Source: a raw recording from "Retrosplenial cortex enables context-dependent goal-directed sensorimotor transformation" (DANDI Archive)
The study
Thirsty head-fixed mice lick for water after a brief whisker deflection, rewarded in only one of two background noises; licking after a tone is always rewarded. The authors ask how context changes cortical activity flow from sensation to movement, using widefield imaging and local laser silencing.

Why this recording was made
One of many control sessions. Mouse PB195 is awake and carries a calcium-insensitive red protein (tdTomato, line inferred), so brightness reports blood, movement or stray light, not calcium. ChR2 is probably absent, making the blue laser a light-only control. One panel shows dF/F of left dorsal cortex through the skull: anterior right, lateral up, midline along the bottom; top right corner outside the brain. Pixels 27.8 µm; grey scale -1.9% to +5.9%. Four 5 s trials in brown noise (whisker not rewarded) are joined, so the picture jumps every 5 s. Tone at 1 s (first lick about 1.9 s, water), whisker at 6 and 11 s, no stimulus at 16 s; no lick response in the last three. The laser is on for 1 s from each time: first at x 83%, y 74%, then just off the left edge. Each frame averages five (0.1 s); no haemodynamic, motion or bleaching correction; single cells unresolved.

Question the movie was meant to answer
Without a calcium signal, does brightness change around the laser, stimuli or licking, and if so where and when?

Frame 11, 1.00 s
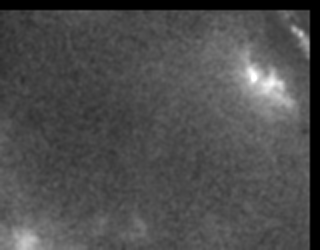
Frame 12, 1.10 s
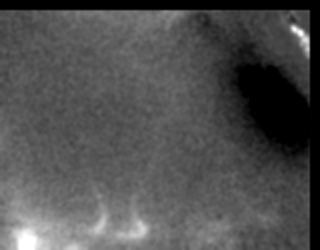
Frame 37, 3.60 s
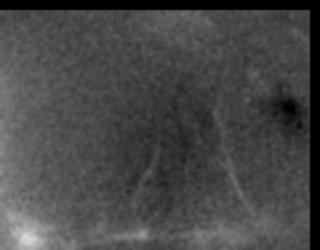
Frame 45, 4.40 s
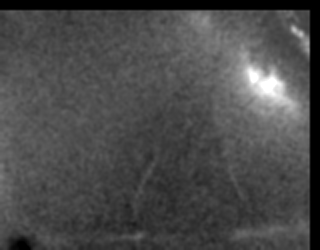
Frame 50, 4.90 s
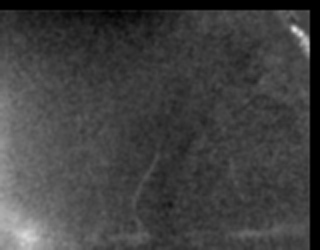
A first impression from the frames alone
Individual midline veins change at different times, and the visible brightening moves from the sinus end outward. Seen: at 1.1 s only the ends nearest the midline of the two more posterior lines are bright. By 1.7-2.8 s the lines are longer and the anterior one has joined. At 3.4-3.9 s the posterior line is lost, the middle and anterior lines are clear well away from the midline, and their bases have faded. At 4.9 s the middle line is much the clearest. At 16.7 s the anterior line alone stands out dark. Established: haemoglobin absorbs light, so a vein holding less blood looks brighter. Inference: one lamp change or one brain shift should not give neighbouring veins separate time courses. Veins may empty first beside the sagittal sinus, with emptying spreading toward the cortex, and each may then refill at its own rate. Uneven background glow could exaggerate the apparent spread.

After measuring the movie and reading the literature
Neighbouring midline veins brighten differently; outward spread unproven
In one trial of one mouse, three neighbouring midline veins brightened on different schedules, and the sinus-side end of one of them rose and fell with the sinus, but emptying that travels outward from the sinus was not shown, and it is untested whether less blood, better-oxygenated blood or tissue movement caused the brightening.

First the limits. Registration, vessel diameter and two-colour reflectance could not be tested, and the outward spread was tested and not supported.

The first reader described the picture well. From 1.1 s the sinus and the ends of the two posterior veins brighten; later the middle and anterior veins are clearest away from the midline, while the posterior vein has nearly gone. Between frames 16-23 and 35-45 the posterior second quarter falls from 0.68 to 0.08% while the anterior one rises from 0.39 to 0.73%. One time course does not fit. Profiles are symmetric and survive another background fit, so sideways motion and uneven glow do not draw the lines. The negative correlations between veins depend on omitting the first ten frames; the second component does not.

Emptying outward from the sinus is not established. One posterior quarter lags by 0.2 s but the farthest does not. Signal falls with distance, so a growing signal lengthens the visible line. In 0 of 2 other PB195 movies did it spread outward; in a quiet one the outer vein is level with or ahead of the sinus.

I favour two overlapping signals, at about 60%. The posterior base follows the sinus in 3 of 3 PB195 movies, even with a distant unclipped sinus region (r=0.92-0.96), and clearly steps beyond its outer part at 4 of 5 sinus steps. The middle base clearly does so once and the anterior base never as strongly, so this is not a rule for vein ends. In the quiet session the outer posterior vein follows the sinus too. Only 2 of 5 steps coincide with large anterior-edge change, so movement as trigger is plausible but untested. Laser and stimulus are not required: the sinus and bases brighten at 18.7 s without either, outer segments rising less. In PB197 a sinus pulse precedes lasting brightening, but there the anterior base also stays bright.

What the brightening means is open. The fast part may be sinus volume or vertical displacement. The slow part may be less blood or better-oxygenated blood; pial veins reportedly dilate during running, which counts against emptying.

Nearest known is Eyre et al.: an early haemoglobin fall in midline draining veins at movement onset. The source-paper passages searched mention no veins. Left as new is the difference between neighbouring veins, and between the base and outer part of one vein, resting mainly on one trial. Joining and averaging could not create these time courses, though F0 division and clipping affect base and sinus amplitudes.

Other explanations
1. Emptying travelling outward from the sinus: about 8%. For: posterior q3 lags the base by about 0.2 s in both fits. Against: farthest quarter not latest; no growth outward in 2 of 2 rec_16214280 episodes; in rec_16214270 the first half shows no lag and in the second half the outer posterior segments lead the sinus by 0.2-0.4 s.

2. One homogeneous signal plus amplitude differences: about 10%. For: rec_16214270 posterior-middle r=0.92-0.99. Against: a second component in main trial 1.

3. Uneven glow or lamp change: under 5% for the lines. Against: survive three background treatments. Scattered sinus light could still enlarge base amplitudes.

4. Sideways shift: under 5% for the lines (symmetric profiles).

5. Vertical shift, defocus or dural compression: about even odds as cause of the FAST part; not separable from sinus volume change.

6. Oxygenation rather than volume for the SLOW part: about even odds, untested. For: it lasts seconds after movement-like onset, and published pial veins dilate rather than shrink.

7. Direct laser effect: under 3%. Brightening outlasts the laser (off at frame 21) to frame 33, and recurs at 18.7 s without it.

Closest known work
Nearest opened: PMC11931294 (Eyre et al. 2025). SAME: awake head-fixed mice; large midline draining veins entering the sagittal sinus show an early HbT fall at movement onset (minimum -2.77%; 2343 events, 40 mice), larger and faster in the meningeal vein. DIFFERS: locomotion and spectroscopy; in the passages read, no comparison between neighbouring draining veins or along one vein. Its draining vein later rises above baseline.

PMC4181491 (Gao & Drew abstract, opened). SAME: diverse dural vessel responses to running (29 constrict, 8 none, 3 dilate). DIFFERS: two-photon diameters; all pial vessels dilated, which does not match slow blood loss.

PMC12119086 (passages opened). SAME: GFP control signals from haemodynamic occlusion; authors suspect the sagittal sinus contributes separately from local vessels. DIFFERS: no midline veins resolved.

PMC11924840 (not opened; title and abstract opening): where venous collapse starts under raised intracranial pressure; lead only. PMC4764666 could not be opened.

LEFT AS NEW: the vein-by-vein difference and the base-versus-outer split, mainly one trial in one mouse.

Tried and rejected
- Outward propagation: half-rise with noise bootstrap, lag to sinus (unreliable because the ROI clips), cross-correlation in rec_16214270. No consistent order.
- Lateral-motion dipole: not found.
- Laser or reward as necessary trigger: rejected by 18.7 s.
- Adjacent-ROI glow as the whole reason for the base-sinus correlation: tested with a distant unclipped ROI, correlation stays 0.92-0.96.
- 'All vein ends follow the sinus': rejected, middle and anterior bases mostly do not step with it.
- 'Tightly movement-locked': withdrawn, 2 of 5 steps.
- 'Veins always keep separate time courses': rejected (rec_16214270 posterior-middle r=0.92-0.99).
- Excerpting or averaging: frames 1-50 are one unbroken trial, and subtracting each pixel's 25th percentile only shifts its zero, so neither creates the time courses. Averaging five raw frames blurs anything under 0.1 s. Dividing by a low F0 can exaggerate base amplitude, and 8-bit clipping flattens the near-sinus plateau. A flat projection cannot separate vertical movement from blood change.

